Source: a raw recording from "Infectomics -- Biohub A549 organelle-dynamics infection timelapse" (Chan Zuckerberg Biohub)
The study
Live A549 human lung adenocarcinoma cells carrying a fluorescent organelle reporter are imaged in 3D over time on Mantis, a label-free and light-sheet fluorescence microscope, with or without virus. With this marker the experiment has six Zika fields (MOI 5, well A2) and six uninfected fields (well A1). The collection was made to follow organelles during infection; this field was not chosen for what it shows.

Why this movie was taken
It is one of the Zika fields, MOI 5. Top panel: fluorescence, green = SEC61B (endoplasmic reticulum), magenta = mCherry viral infection sensor. From general knowledge, not the record, such sensors are anchored in the ER and move into the nucleus once cut by the viral protease. Bottom panel: label-free phase of the same field, one plane. 66 frames, 30 min apart, 3.5 to 36 h after infection; 0.186 µm per pixel. Fluorescence is a projection that may not span the whole cell depth, shown at fixed contrast with gamma 0.7; the brightest parts can saturate. Bleaching, drift and focus are uncorrected. Fields of one well can overlap.

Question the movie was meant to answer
Do the ER marker, the sensor's location and brightness, and the cells' shape change over this period, and if so when and in which cells?

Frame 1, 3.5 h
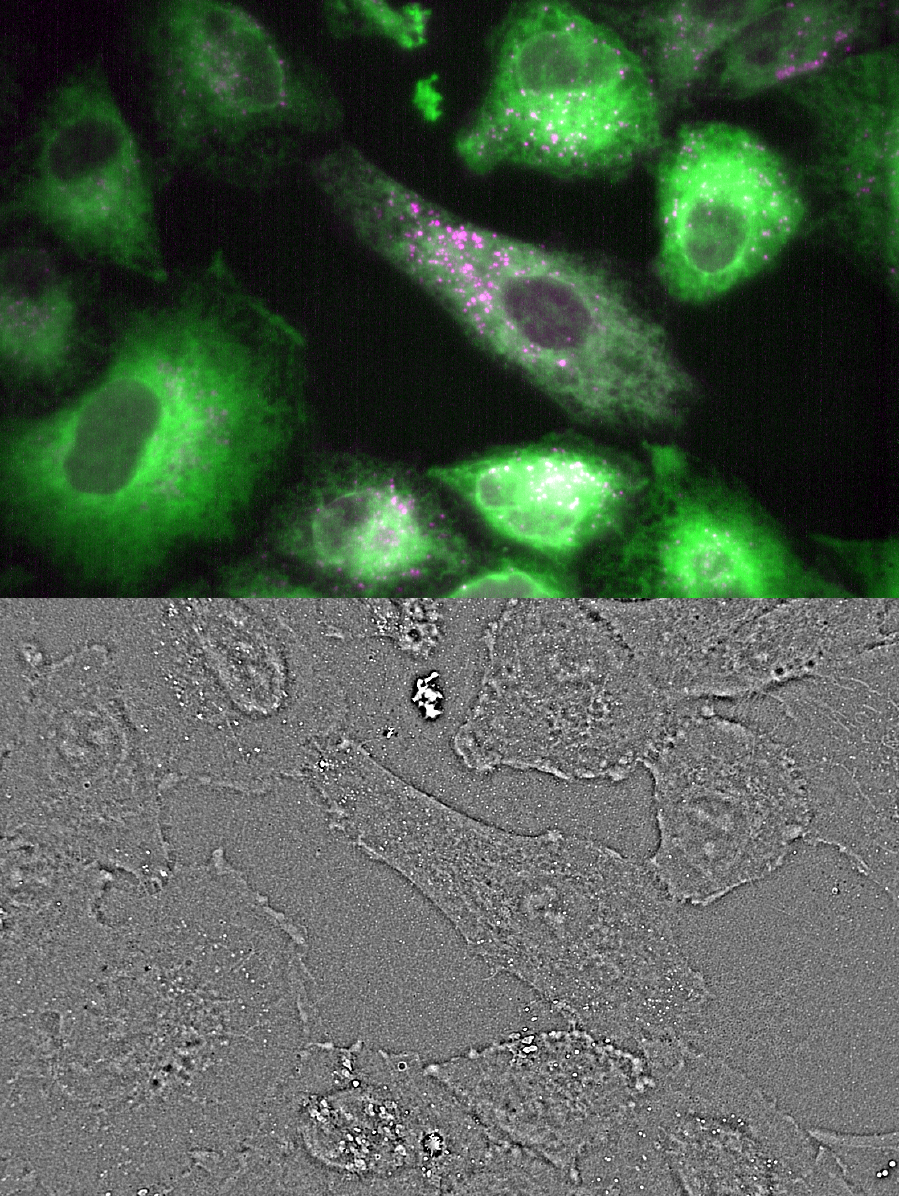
These A549 lung epithelial cells carry two readouts of Zika's main workplace, the endoplasmic reticulum. SEC61B belongs to the translocon, where ribosomes thread new proteins into or across the ER membrane. In most cells it marks dense ER beside the nucleus, a rim at the nuclear envelope and a lacy network thinning toward the periphery, and its level differs widely between cells. From other work, Zika enters by endocytosis, translates its polyprotein at the ER and remodels those membranes into replication sites. Its NS2B-NS3 protease should then cut the sensor, freeing mCherry to enter the nucleus.

At 3.5 h there is no clear sign of that cleavage. The elongated central cell holds the sensor diffusely over its ER and in many puncta on one side of the nucleus, while its nucleus stays darker than the cytoplasm. Its faint nuclear sensor signal could be out-of-focus light or a low baseline, so later change must be judged against it. The puncta, found in many neighbours too, are probably lysosomes or autophagic bodies, since mCherry resists acid and degradation; they need not be viral. Phase shows mostly flat, attached cells with intact margins, so virus may already be inside, but no widespread damage is evident.

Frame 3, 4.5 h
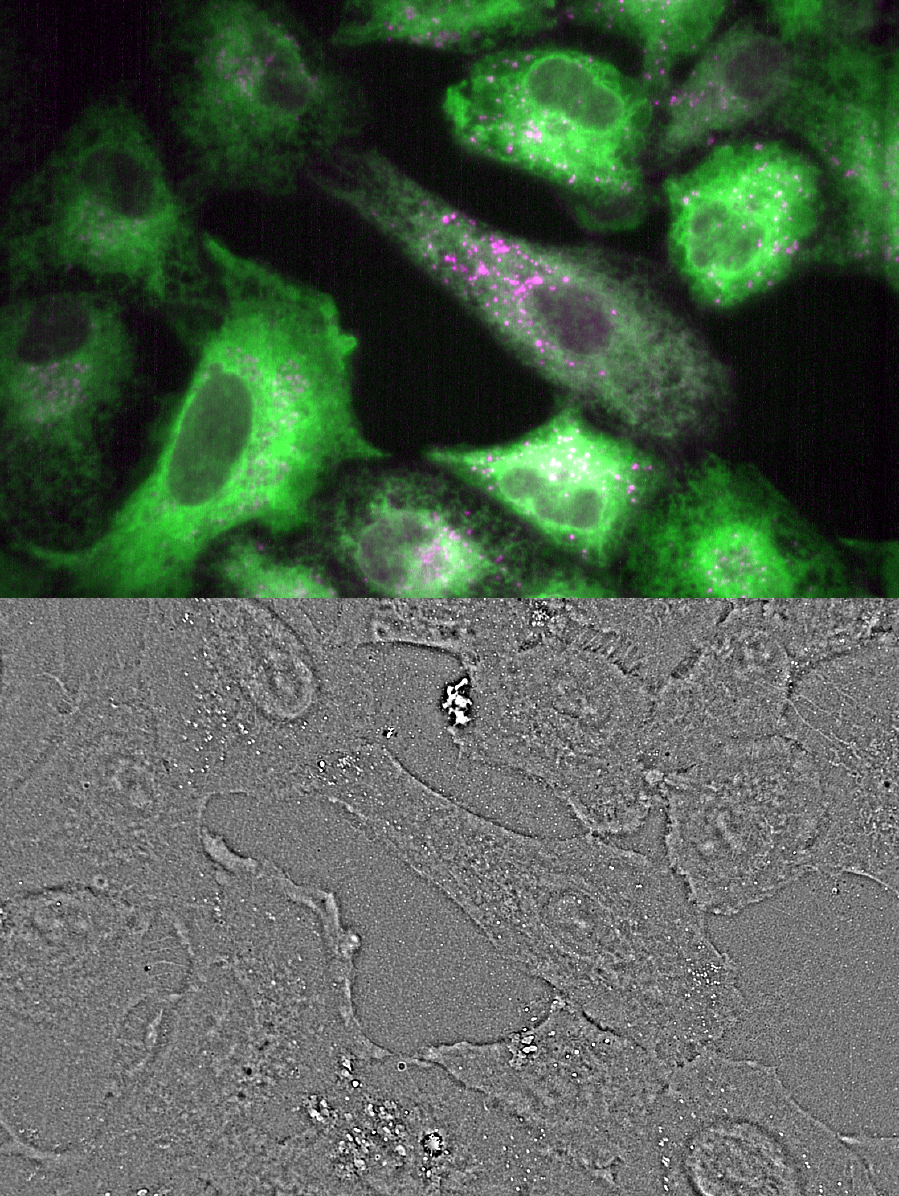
The cells are still migrating rather than showing a recognisable response to Zika. The large SEC61B-bright cell moves into the open space beside the elongated central cell: its nucleus advances about 15 µm in the hour after allowing for a drift of the whole field of about 5 µm, so this is real cell movement. A broad, ruffled front appears by 4.0 h and becomes pointed corners by 4.5 h, with a tapered tail behind. Actin-driven protrusion and rear contraction probably power this, and the ER is carried along. Its brighter ER need not mean more SEC61B, since a narrower, thicker cell or a focus change would look the same.

The sensor gives no evidence of cleavage yet. In the central cell the nucleus remains darker than the surrounding ER, and the puncta rearrange on the same side of it, as expected for mobile lysosomes or autophagic bodies. Phase still shows spread, attached cells, but this cannot exclude early infection.

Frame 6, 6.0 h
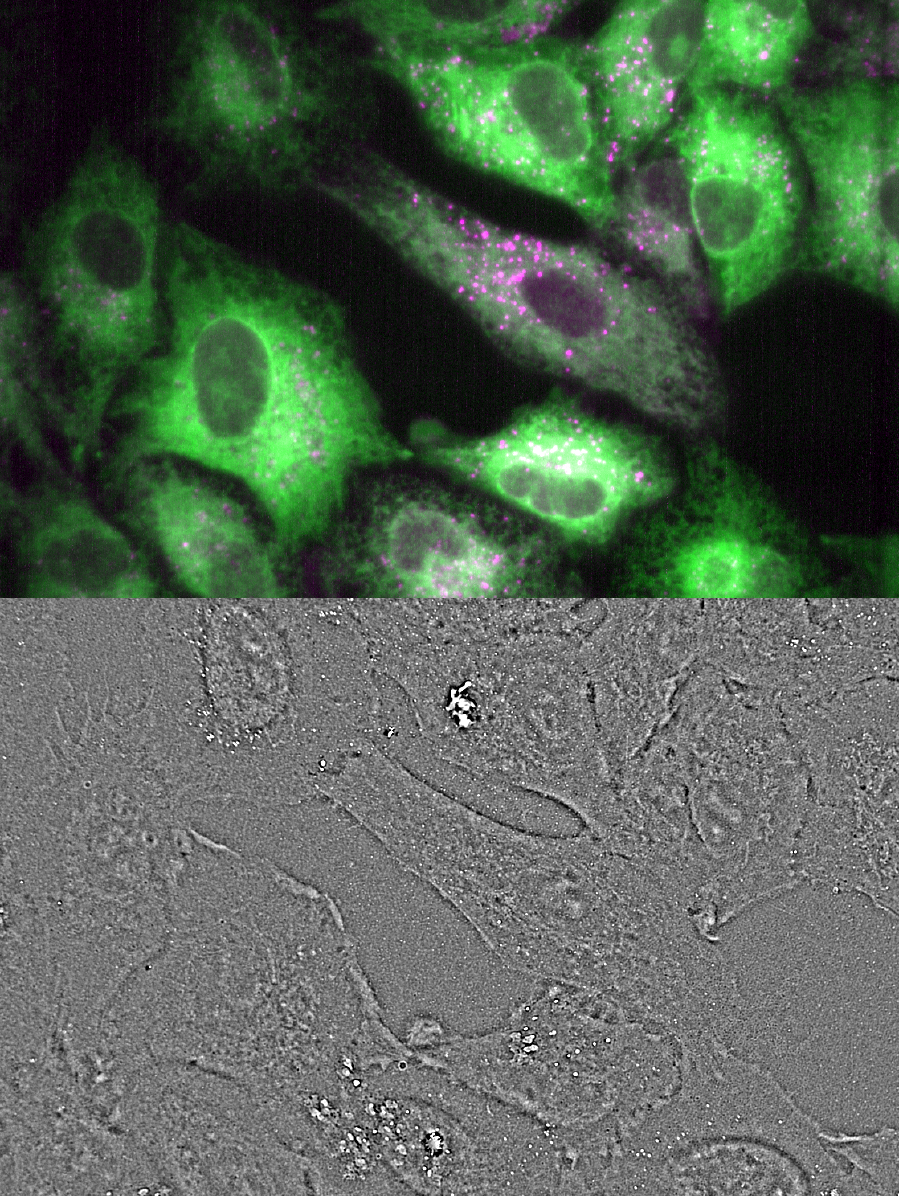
The large SEC61B-bright cell finishes its move by pulling in its rear and spreading. Its long tail shortens between 4.5 and 5.5 h and is gone by 6.0 h, while the nucleus advances roughly 10 µm, slower than before, and the front edge gains little ground. This probably reflects rear adhesions releasing under actomyosin contraction while the front holds. Its ER now grades into a visible lacy network near the front, as expected where the cell flattens. Two other ER-bright cells near the elongated central cell lengthen from compact shapes. Such reshaping fits ordinary A549 motility and points to no viral effect.

A small rounded body with faint SEC61B signal appears at 6.0 h near the tip joining two bright cells, possibly a bleb or retracting protrusion; one frame cannot settle it.

Sensor cleavage remains undetected: the central nucleus stays darker than the surrounding cytoplasm, its weak signal only fluctuating, and the puncta spread somewhat further around it.

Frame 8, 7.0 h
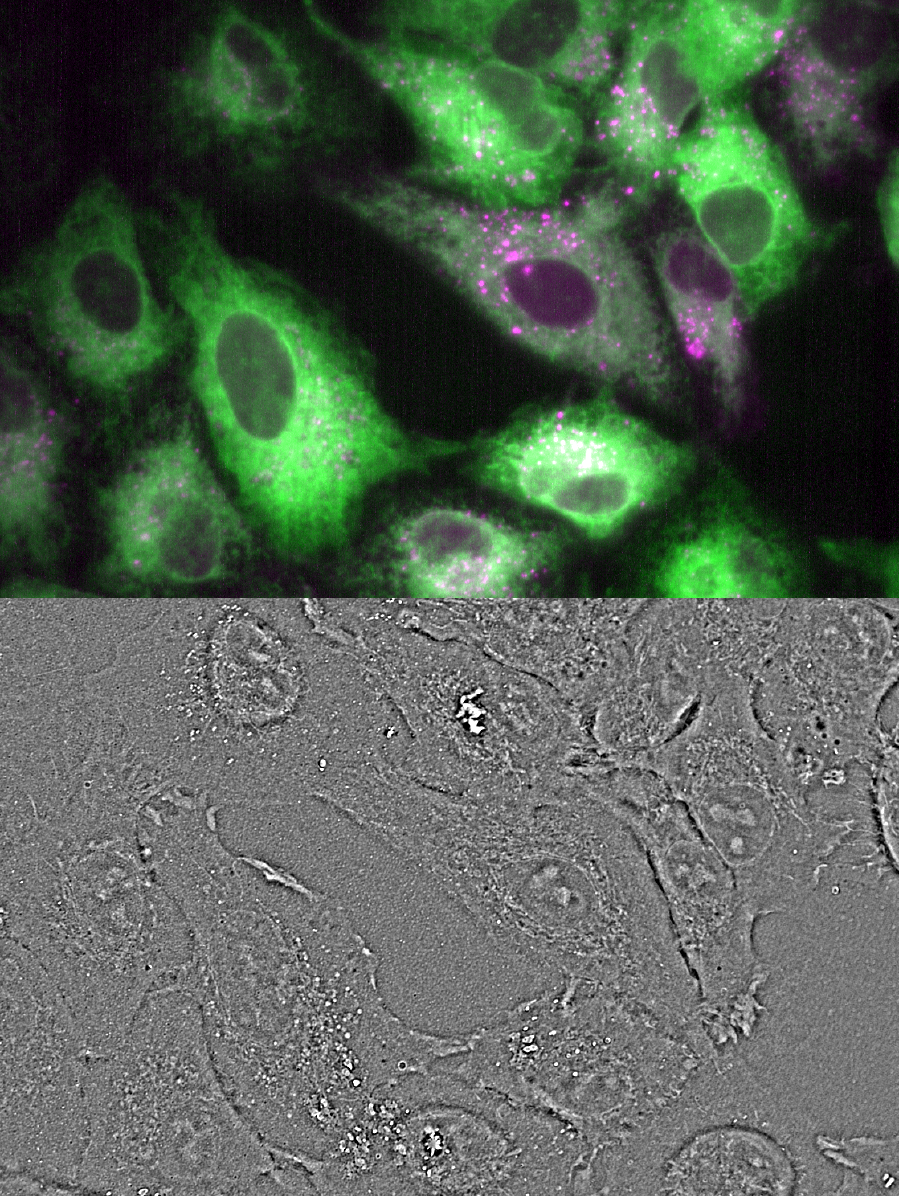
The cells rearrange at the cluster edge, with no recognisable viral response. A small SEC61B-dim cell squeezes out between the elongated central cell and its ER-bright neighbour toward open space; its nucleus advances about 5 µm in the first half hour and roughly 9 µm in the second. By 7.0 h phase shows a ruffled edge at its tip, and its puncta gather ahead of the nucleus. Actin protrusion probably leads, with the puncta held near a forward-facing centrosome, as lysosomes often are in migrating cells. The central cell shortens and broadens, and the gap to the ER-bright cell above it closes. The large ER-bright cell narrows and extends a pointed end.

The small rounded body disappears by 6.5 h, favouring a transient bleb or retraction remnant.

The central and small cells' nuclei stand out more clearly, but remain dimmer in sensor than their cytoplasm. Nucleoli sharpen in phase too, so focus or flattening could explain this; cleavage is not established.

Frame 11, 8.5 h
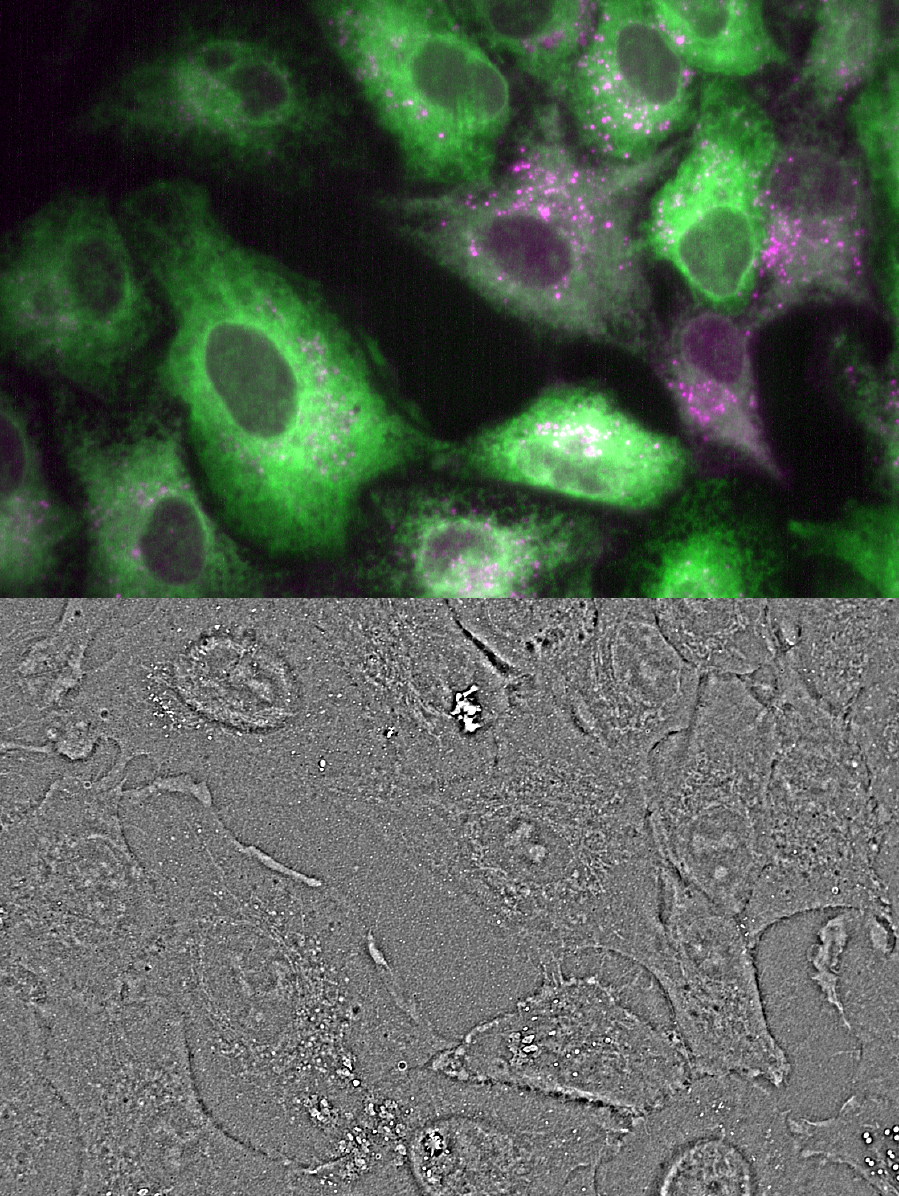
The cluster's cells move in company toward open space, still with no recognisable Zika response. The small SEC61B-dim cell slows as it clears the gap, its nucleus advancing about 6 µm in the first half hour, then about 3 µm in each of the next two. Its ruffled front narrows to a point, probably as broad actin protrusion gives way to contraction. A second ER-dim, puncta-rich cell accelerates down beside the ER-bright neighbour, its nucleus travelling over 20 µm. By 8.5 h its smooth concave margin suggests a contractile edge held between adhesions.

The brightest cell becomes lens-shaped, possibly contracting and thickening. Its two ER-rimmed nuclear profiles, visible since about 4 h, could be two nuclei or lobes of one.

Sensor cleavage remains unestablished: nuclear signal looks weaker in the central cell but slightly stronger in the small cell, without steady accumulation. Changing cell thickness or focus could explain both. The puncta move with the cells, consistent with lysosomes.

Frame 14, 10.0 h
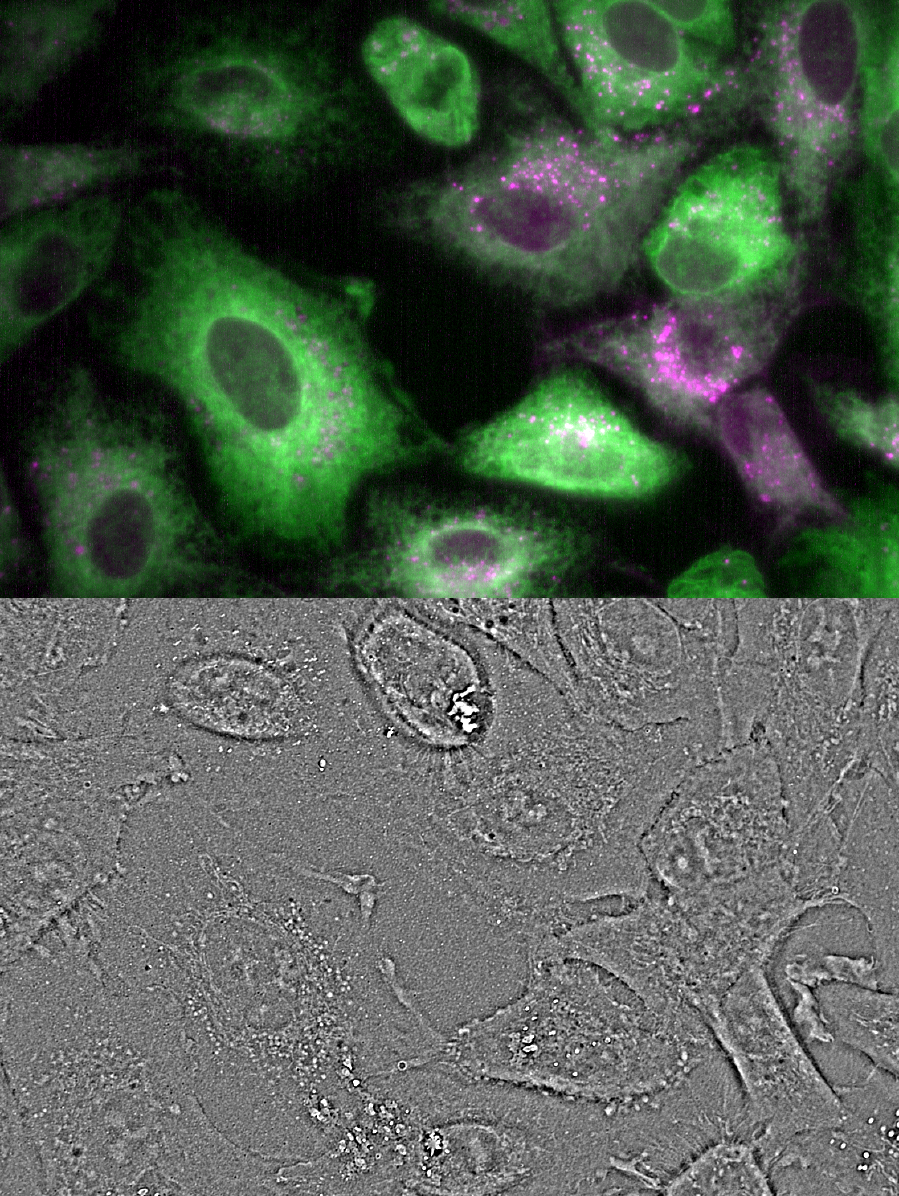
The second ER-dim, puncta-rich cell squeezes under or over its ER-bright neighbour and enters the gap behind the small cell. Its nucleus covers roughly 8, 14, then 10 µm in successive half hours, and by 10.0 h it has sent a pointed protrusion between the central and brightest cells. Its puncta form a dense crescent largely ahead of the nucleus, again fitting lysosomes near a forward-facing centrosome. The small cell moves on more slowly and stretches into a straight-sided band, probably under tension between its adhesions.

The spread ER-bright cell above the central cell narrows by 9.5 h, then contracts abruptly into a compact oval by 10.0 h, with a strong phase border and fine lines at its base that resemble retraction fibres. Mitotic rounding is plausible, but an irregular SEC61B-poor region is not proof of it; contraction or early detachment, viral or not, remains possible.

Nuclear sensor fluctuates in the central cell without sustained accumulation, so cleavage remains unestablished.

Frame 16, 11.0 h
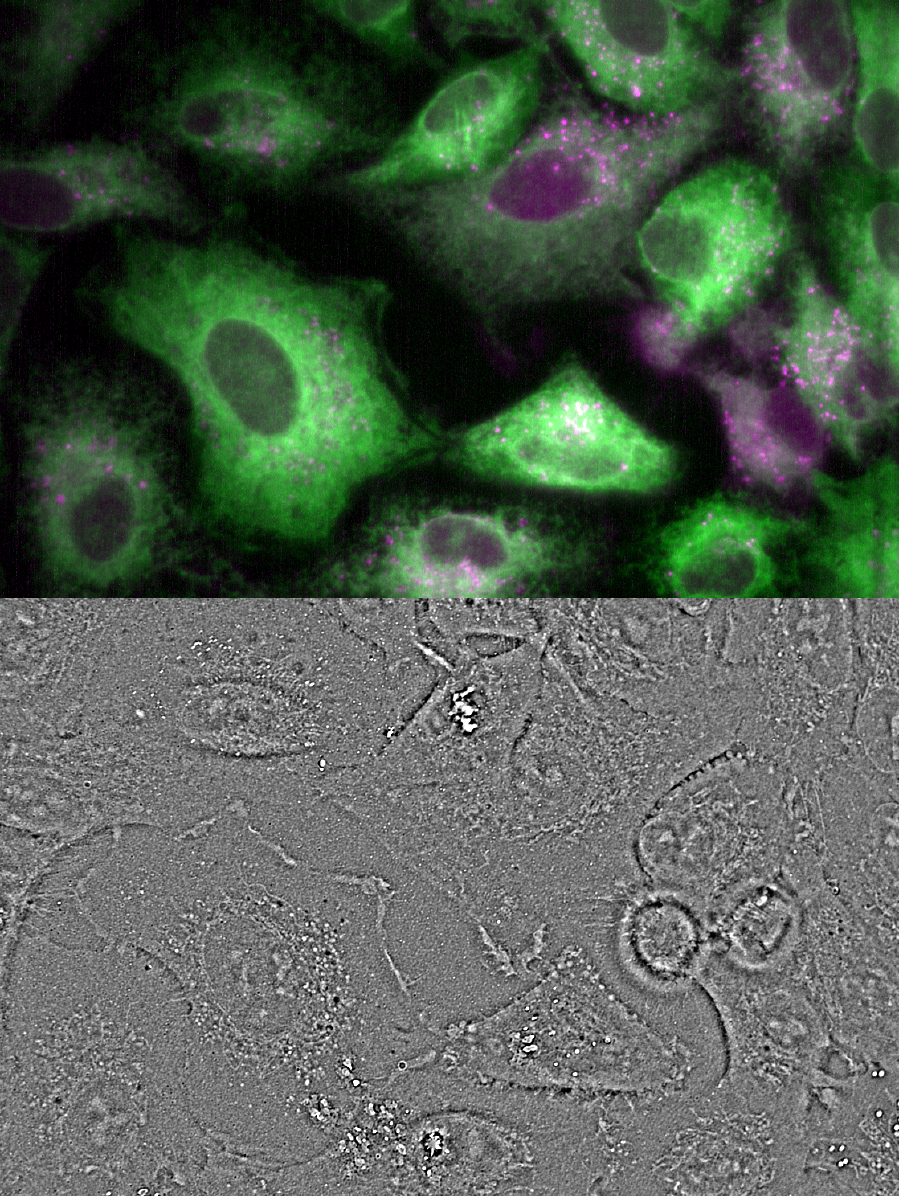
Two cells probably divide, which shows that exposure to Zika has not blocked the cell cycle in either. The puncta-rich cell in the gap gathers its puncta into a tight juxtanuclear mass by 10.5 h. By 11.0 h it is replaced by two rounded bodies joined by a narrow neck and fringed with fine retraction fibres. This fits late cytokinesis; rounding lifts the daughters, which would explain their blurred ER and sensor. Mitosis would have been quick and was not seen, so death with blebbing remains a weaker alternative.

The compact oval cell's contraction now looks mitotic: by 10.5 h two ER-bright cells flank its former position and are spreading, the lower with a clear nuclear rim at 11.0 h.

The small cell shortens and broadens, perhaps as tension with its rounding neighbour is lost. In the central cell the nuclear sensor strengthens over both frames and by 11.0 h slightly exceeds the diffuse cytoplasmic level for the first time. This is the best hint of cleavage so far, but it must persist to outweigh flattening or focus. The small cell's nucleus shows no comparable rise and stays at its earlier level.

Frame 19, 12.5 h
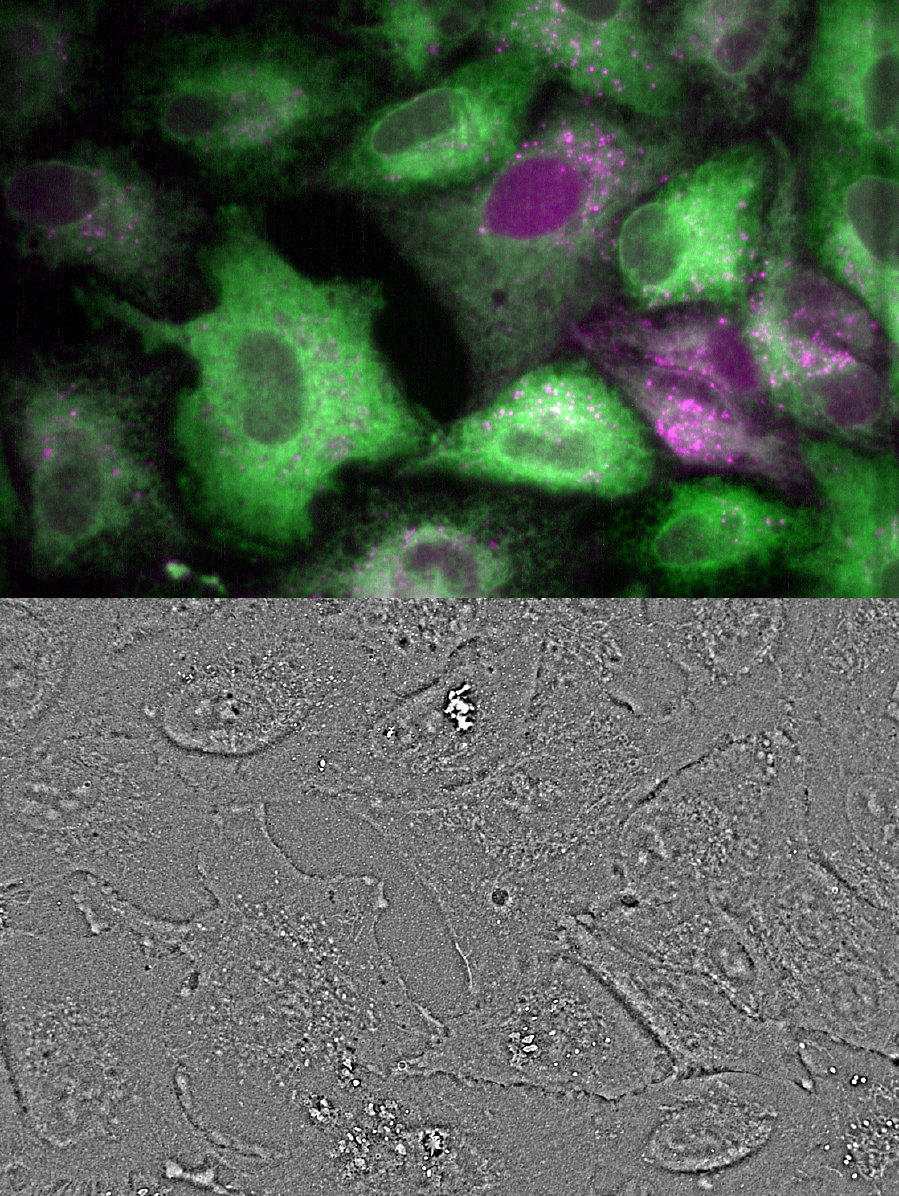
The division in the gap is now well supported: its rounded bodies flatten within half an hour instead of fragmenting. One daughter spreads along the brightest cell, carrying dense puncta that hide its nucleus; the other probably settles beside the puncta-rich neighbour, where a new nuclear profile appears by 11.5 h. The first daughter and the small cell then slide past each other, and the small cell's nucleus reverses by roughly 14 µm.

The central cell gives the first sustained evidence consistent with sensor cleavage. Its nuclear mCherry keeps rising and by 12.5 h exceeds the surrounding diffuse signal, while nearby ER-bright cells' nuclei stay dim. That makes a field-wide focus change unlikely, so viral protease activity is now the probable explanation; the small cell's nucleus is less certain. The central cell still spreads into open space, so it shows no damage. Its single ER-free vacuole, about 3 µm, could be a macropinosome.

The large ER-bright cell retracts one side, leaving a narrow tail, as in ordinary migration.

